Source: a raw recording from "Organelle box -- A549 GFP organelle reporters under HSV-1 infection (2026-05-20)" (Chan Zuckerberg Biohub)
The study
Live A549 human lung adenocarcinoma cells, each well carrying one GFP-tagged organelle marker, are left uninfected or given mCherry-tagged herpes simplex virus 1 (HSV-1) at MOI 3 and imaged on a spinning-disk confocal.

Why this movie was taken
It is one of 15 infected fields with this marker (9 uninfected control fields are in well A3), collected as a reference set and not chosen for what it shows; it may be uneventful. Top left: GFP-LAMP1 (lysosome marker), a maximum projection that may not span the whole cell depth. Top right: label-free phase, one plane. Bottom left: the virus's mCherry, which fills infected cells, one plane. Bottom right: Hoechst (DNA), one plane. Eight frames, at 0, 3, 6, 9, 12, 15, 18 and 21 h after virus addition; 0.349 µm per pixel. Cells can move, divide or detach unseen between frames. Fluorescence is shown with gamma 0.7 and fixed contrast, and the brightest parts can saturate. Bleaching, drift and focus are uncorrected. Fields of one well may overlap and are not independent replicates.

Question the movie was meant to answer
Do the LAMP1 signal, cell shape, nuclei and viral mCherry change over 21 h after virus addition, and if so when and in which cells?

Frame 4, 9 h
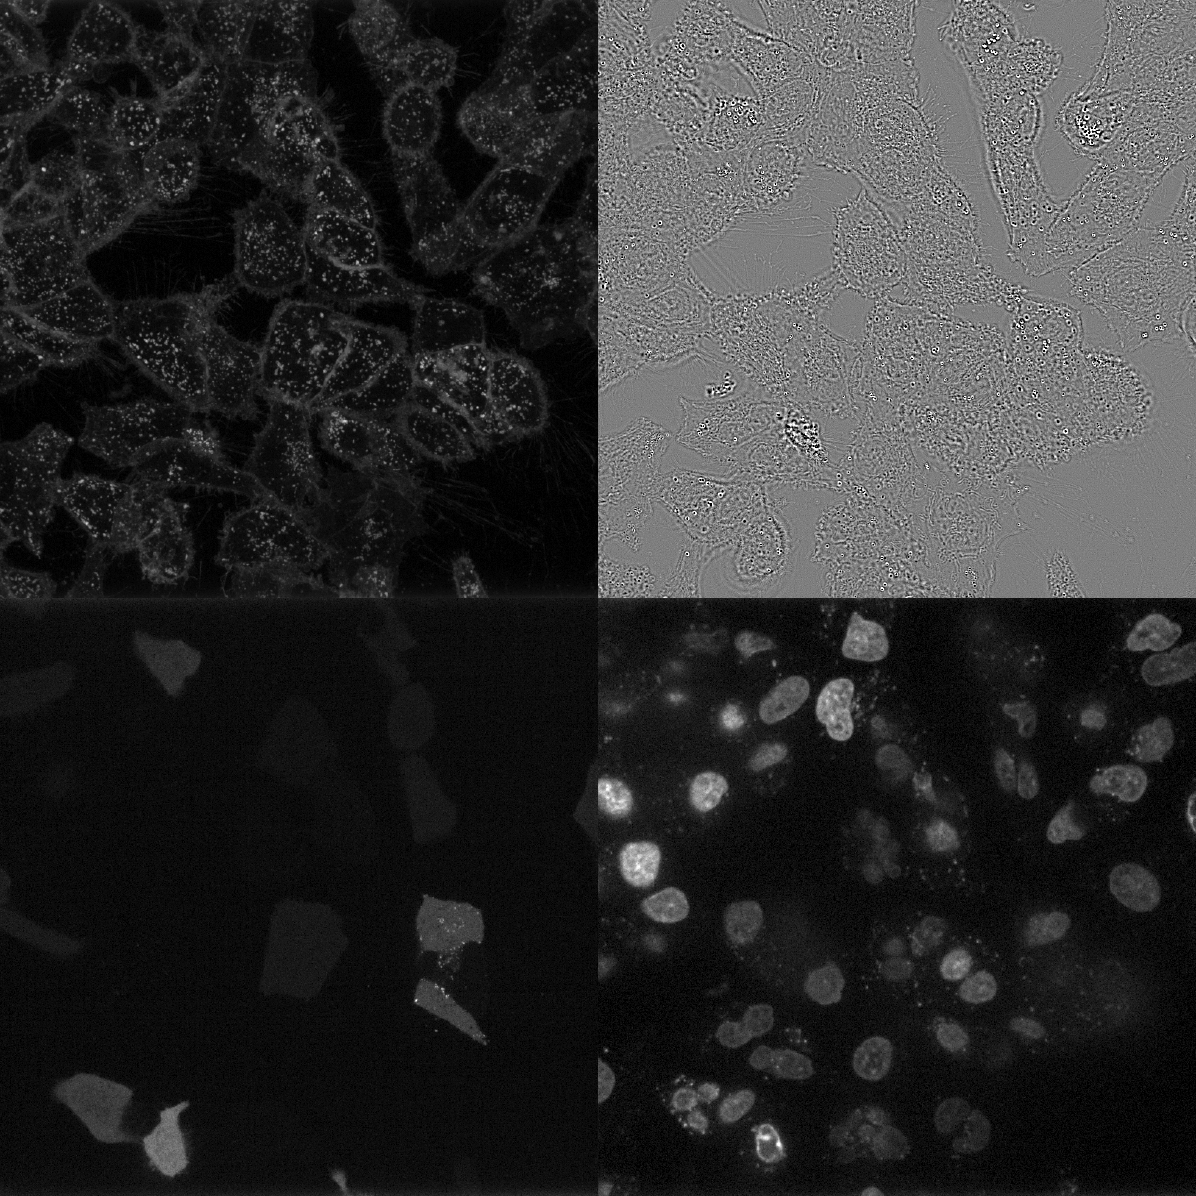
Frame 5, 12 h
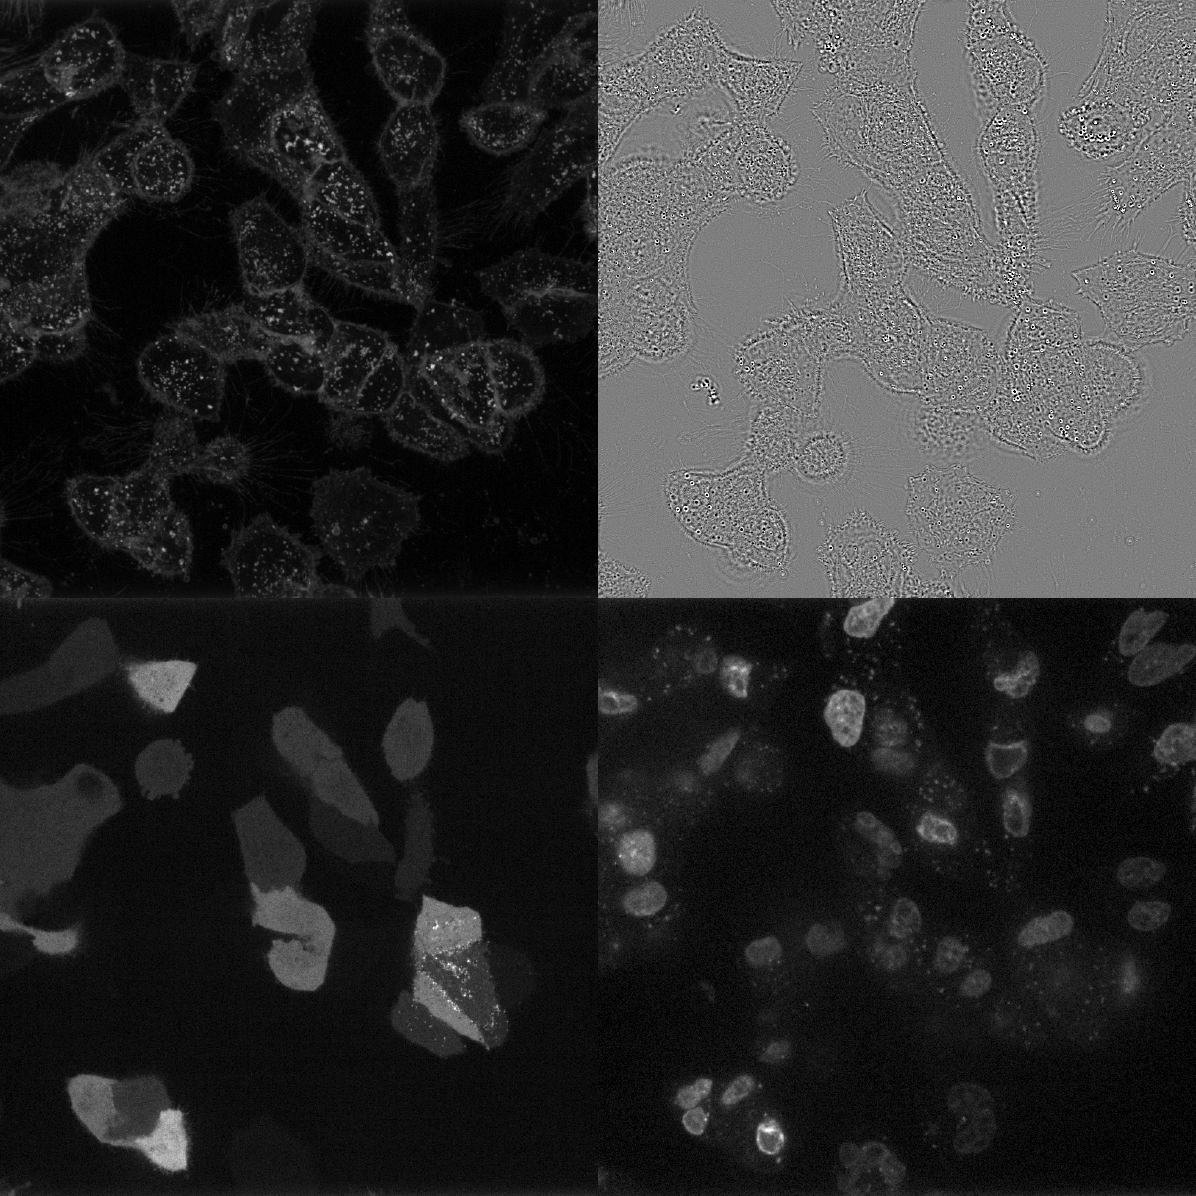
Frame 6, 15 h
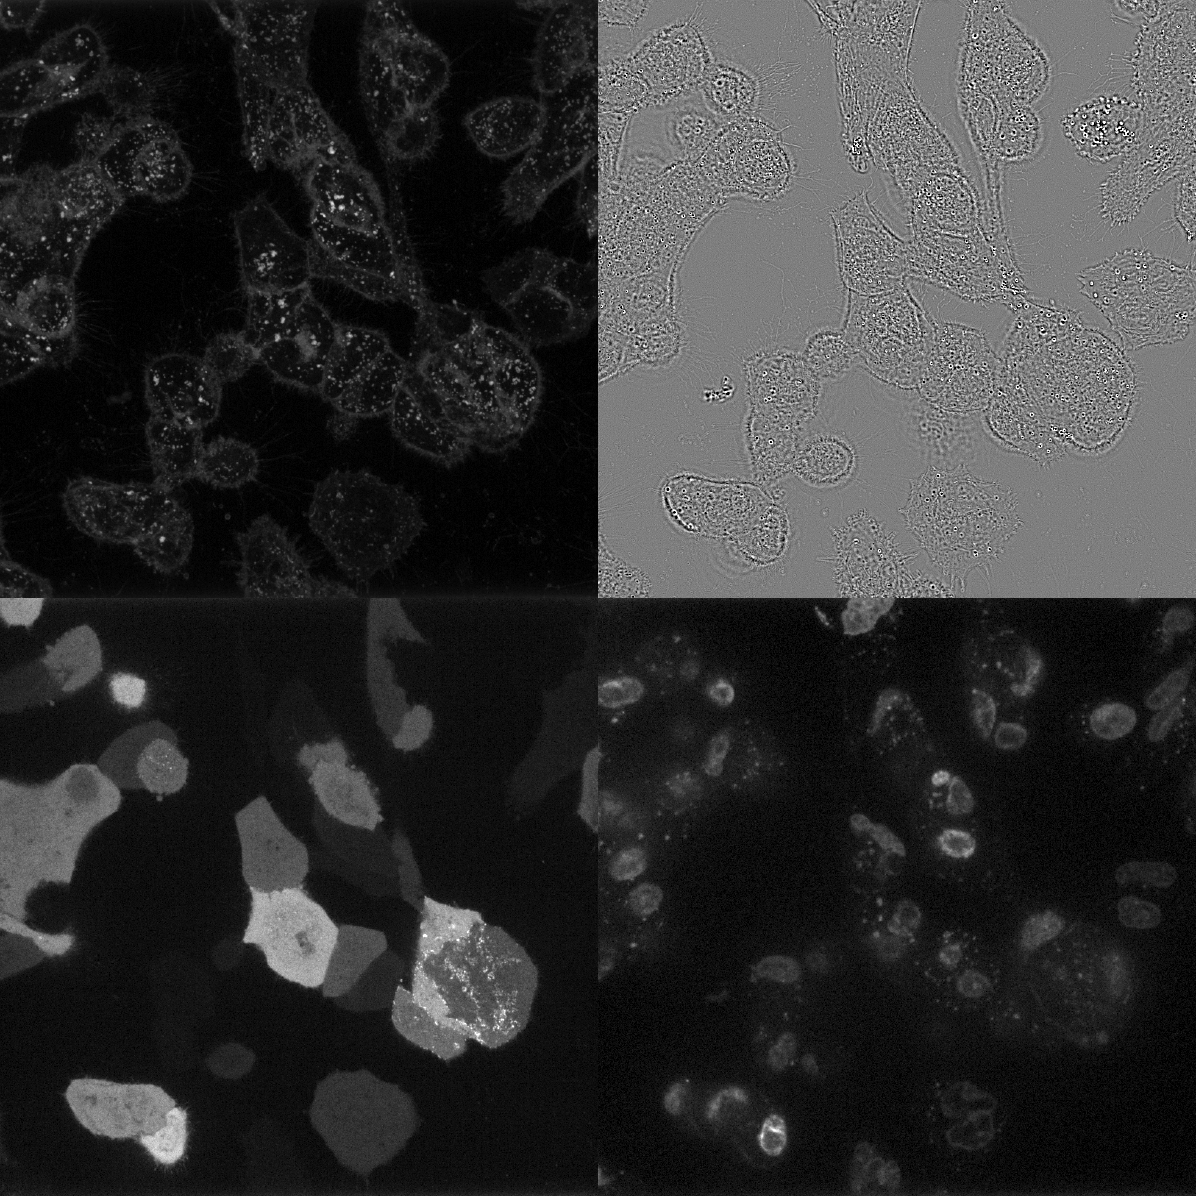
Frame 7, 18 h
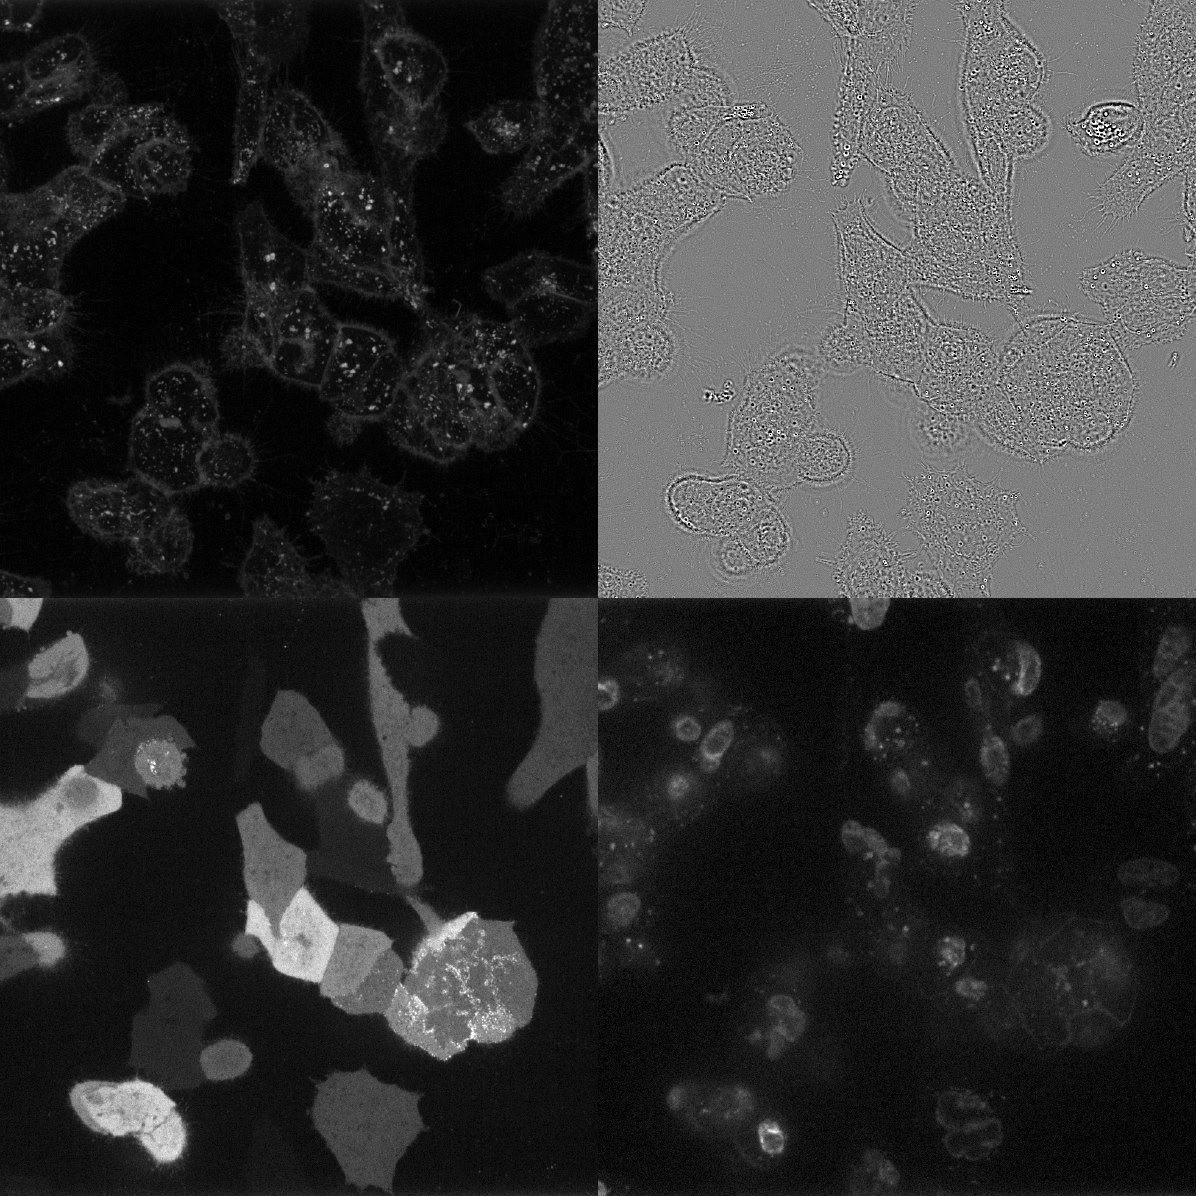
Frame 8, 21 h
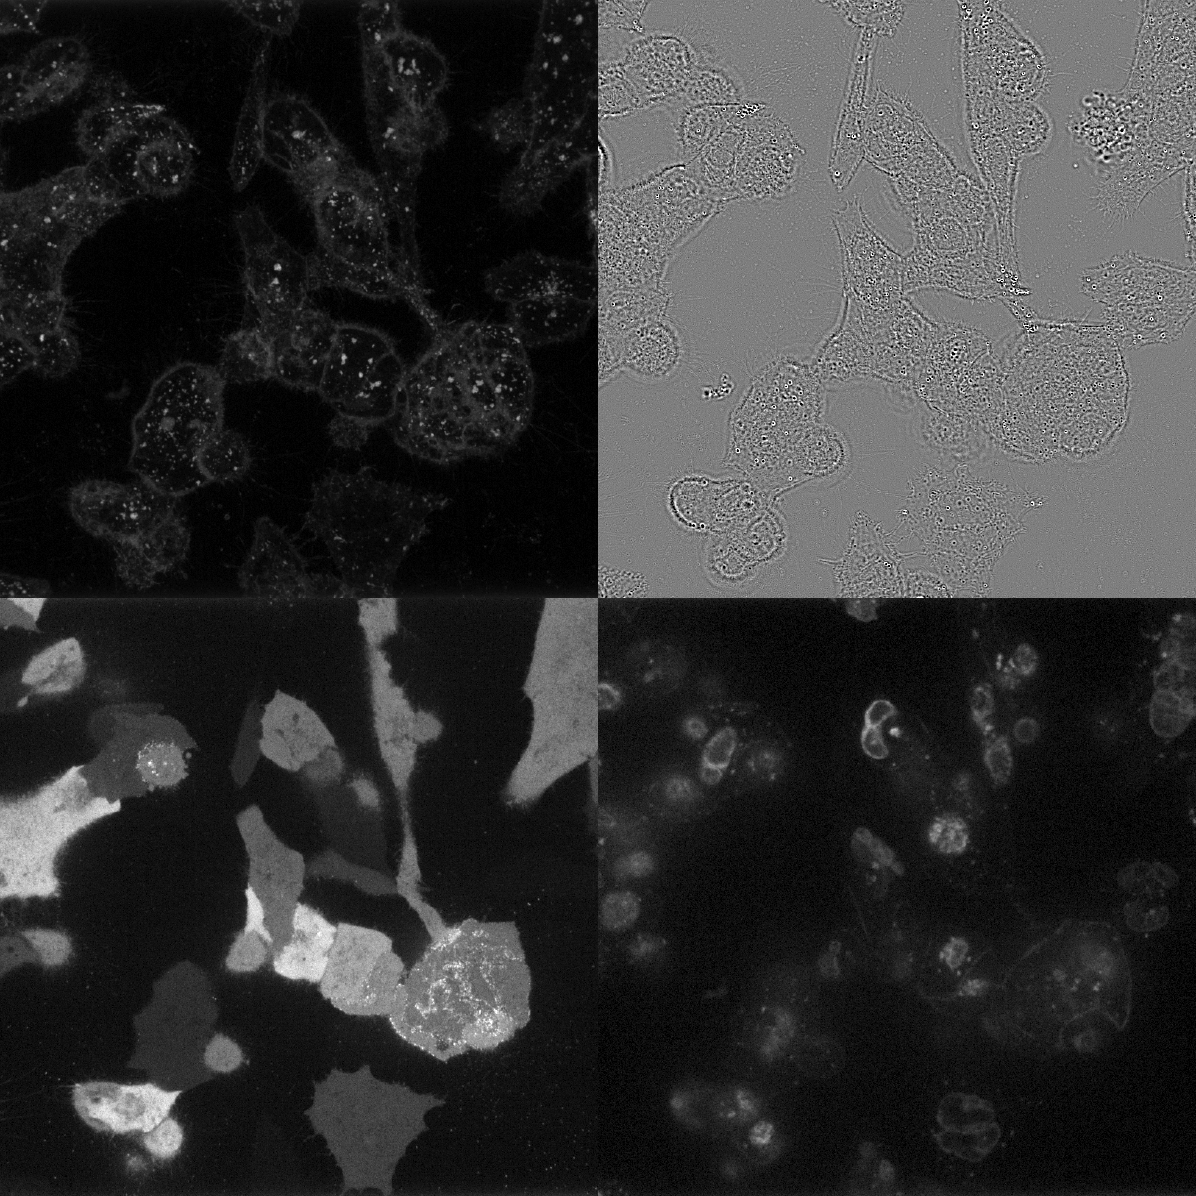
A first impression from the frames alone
MCherry puncta precede diffuse mCherry in one cell, then form branching tracks in the fused body. At 9 h the cell between two bright neighbours holds puncta with little diffuse signal. Puncta multiply at 12 h and from 15 h line up in branching tracks that rearrange by 21 h. A soluble reporter should fill the cytoplasm, and most equally bright cells elsewhere look smooth. Candidates are neighbour-derived material taken up into endosomes or lysosomes, virions or debris trapped in folds and clefts between cells, mCherry aggregates, or remnants of the walls of fusing cells. Tracks that trace former cell contacts would favour clefts or membrane remnants. Puncta before diffuse signal favour transfer from neighbours.

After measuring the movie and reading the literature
Red specks multiply in herpes-infected cell groups
In lung cells infected with a red-tagged herpes virus, bright red specks appear from about 9 hours and later form rows that partly follow cell membranes, but the images show neither that the specks come before the cell's own red glow nor what they are or where they come from.

The headline order fails first. It rests on one cell, which at 6 h had neither diffuse mCherry nor puncta above noise and at 9 h had both. Part of the first cluster lies in a hazy patch joined to a bright neighbour, probably an overlapping process. In the best other candidate, a B_3_15 cell, a slight diffuse signal was present at 9 h before any spots. So puncta-first is shown in 0 of 2 cells examined.

What is seen: granules rise from 1 spot at 6 h to 76 at 9 h and 182 at 21 h in this cell group. They appear in 4 of 4 infected fields and not in 2 of 2 uninfected ones. All infected fields share one well. At 9 h, 16 of 30 segmented bright objects already carry at least three spots, so the middle cell is not unusual.

Where they sit is only partly settled. An initial test put puncta on smooth LAMP1 membrane at all five times, but its map also picked up lysosomes. With lysosomal spots masked, the main group is at chance at 9 and 12 h and associated at 15, 18 and 21 h; in four other groups 5 of 16 frames are positive, including all four at 18 h. Puncta are not enriched on LAMP1 spots in 17 of 21 tests. Thus late tracks tend to follow membrane; early granules are unplaced. One plane is being compared with a projection.

Source is untested. At 9 h puncta over dim areas lie near bright cells in 4 of 4 fields, on 4-19 puncta each, but this is weak or reversed at 12 h, and overlapping processes would look alike. Off-cell spots rise in 2 of 4 infected fields. Density rises with expression, and most later spots lie within object outlines, which suits intracellular products.

The group is not a fully mixed syncytium, since brightness plateaus persist; partial fusion is possible.

I favour reporter-bearing particles or fragments held partly at membranes (45%) over the cells' own intracellular granules (35%). Both are inference. HSV-1 particles gathering at edges and contacts is known (PMC10883806), as is surface retention (PMC8704881). What remains new is at most a description with an unnamed cell-filling reporter in A549 cells. Stacks, a surface stain and imaging every few minutes from 6 h would decide.

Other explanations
(1) The cell's own intracellular products, virus-assembly structures or mCherry aggregates: about 35%. For: density rises with diffuse class at 15 h (main 1.8, 10.4, 37.1, 32.2, 36.7; B_3_13 13.7, 26.3, 39.7, 67.5, 23.2; B_3_14 7.4, 18.2, 28.7, 23.4, 51.3; B_3_15 21.4, 33.6, 44.2, 63.2, 41.6 per 1000 µm²), and most spots are inside object outlines. Against: patchy (half the inner spots in 8 of 87, 17 of 104, 22 of 153, 24 of 138 tiles) and some bright objects have none at 15 h.
(2) Uptake into endosomes/lysosomes as the main site: about 12%. Against: no excess on LAMP1 spots in 17 of 21 frame tests, with a working positive control (Hoechst puncta z 8.9, 10.7). For: excess in 4 of 21, mostly at 18 h (main 2.75; B_3_15 2.5, 2.0, and 2.3 at 21 h). LAMP1-poor endosomes are untested.
(3) Remnants of walls of fusing cells: about 8%. Late tracks follow membrane, but plateaus persist and puncta exist at 9 h in single bright cells.
(4) Thin overlapping processes of bright cells: likely for part of the 9 h cluster; does not readily explain beaded tracks. Not a full account.
(5) Noise, hot pixels, display: excluded for the bulk by 2 of 2 uninfected fields.
Projection or excerpting: mCherry is one plane with no time averaging, so the puncta are not a projection product. A plane grazing folds could draw tracks, and a focus change could alter counts. The LAMP1 comparison sets a projection against one plane, so overlap need not mean same depth. Reduction, 8-bit depth and gamma limit size and brightness readings.

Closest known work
Nearest, opened: PMC10883806. HSV-1 particles accumulate over time at cell edges and cell-cell contacts in several cell types and can contribute to cell-cell spread. Same: puncta clustering at borders. Differs: labelled particles (gM-pHluorin, mRFP-VP26), mainly 6-7 h, other cells; here an unnamed mCherry that fills cells, A549, 9-21 h, particle identity unknown. Left as new: at most a description of such granules with this reporter and cell line.
PMC8704881 (review, opened): released virions stay bound to the outer cell surface and gather in pocket-like membrane areas by substrate or neighbours. Differs: virions identified by other methods.
PMC5923088 (opened): microvesicles from HSV-1-infected HOG cells, some with virions, enter naive cells. Differs: isolated vesicles, another cell line.
PMC4482649 (opened by keyword only): nothing relevant returned.
PMC5742154, PMC12510583, PMC3838292: seen in search only, not opened.

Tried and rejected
First sheet test withdrawn as evidence for early frames: not specific, see a check, and replaced by the masked test. The masked test's Hoechst control failed for lack of puncta. LAMP1-spot association: 17 of 21 frames at chance. Nearness at 12 h: weak or reversed. First-frame off-cell spots are noise or hot pixels. Some 15 h plateau readings fell on cell edges and were dropped. 30 segmented objects are not 30 cells.

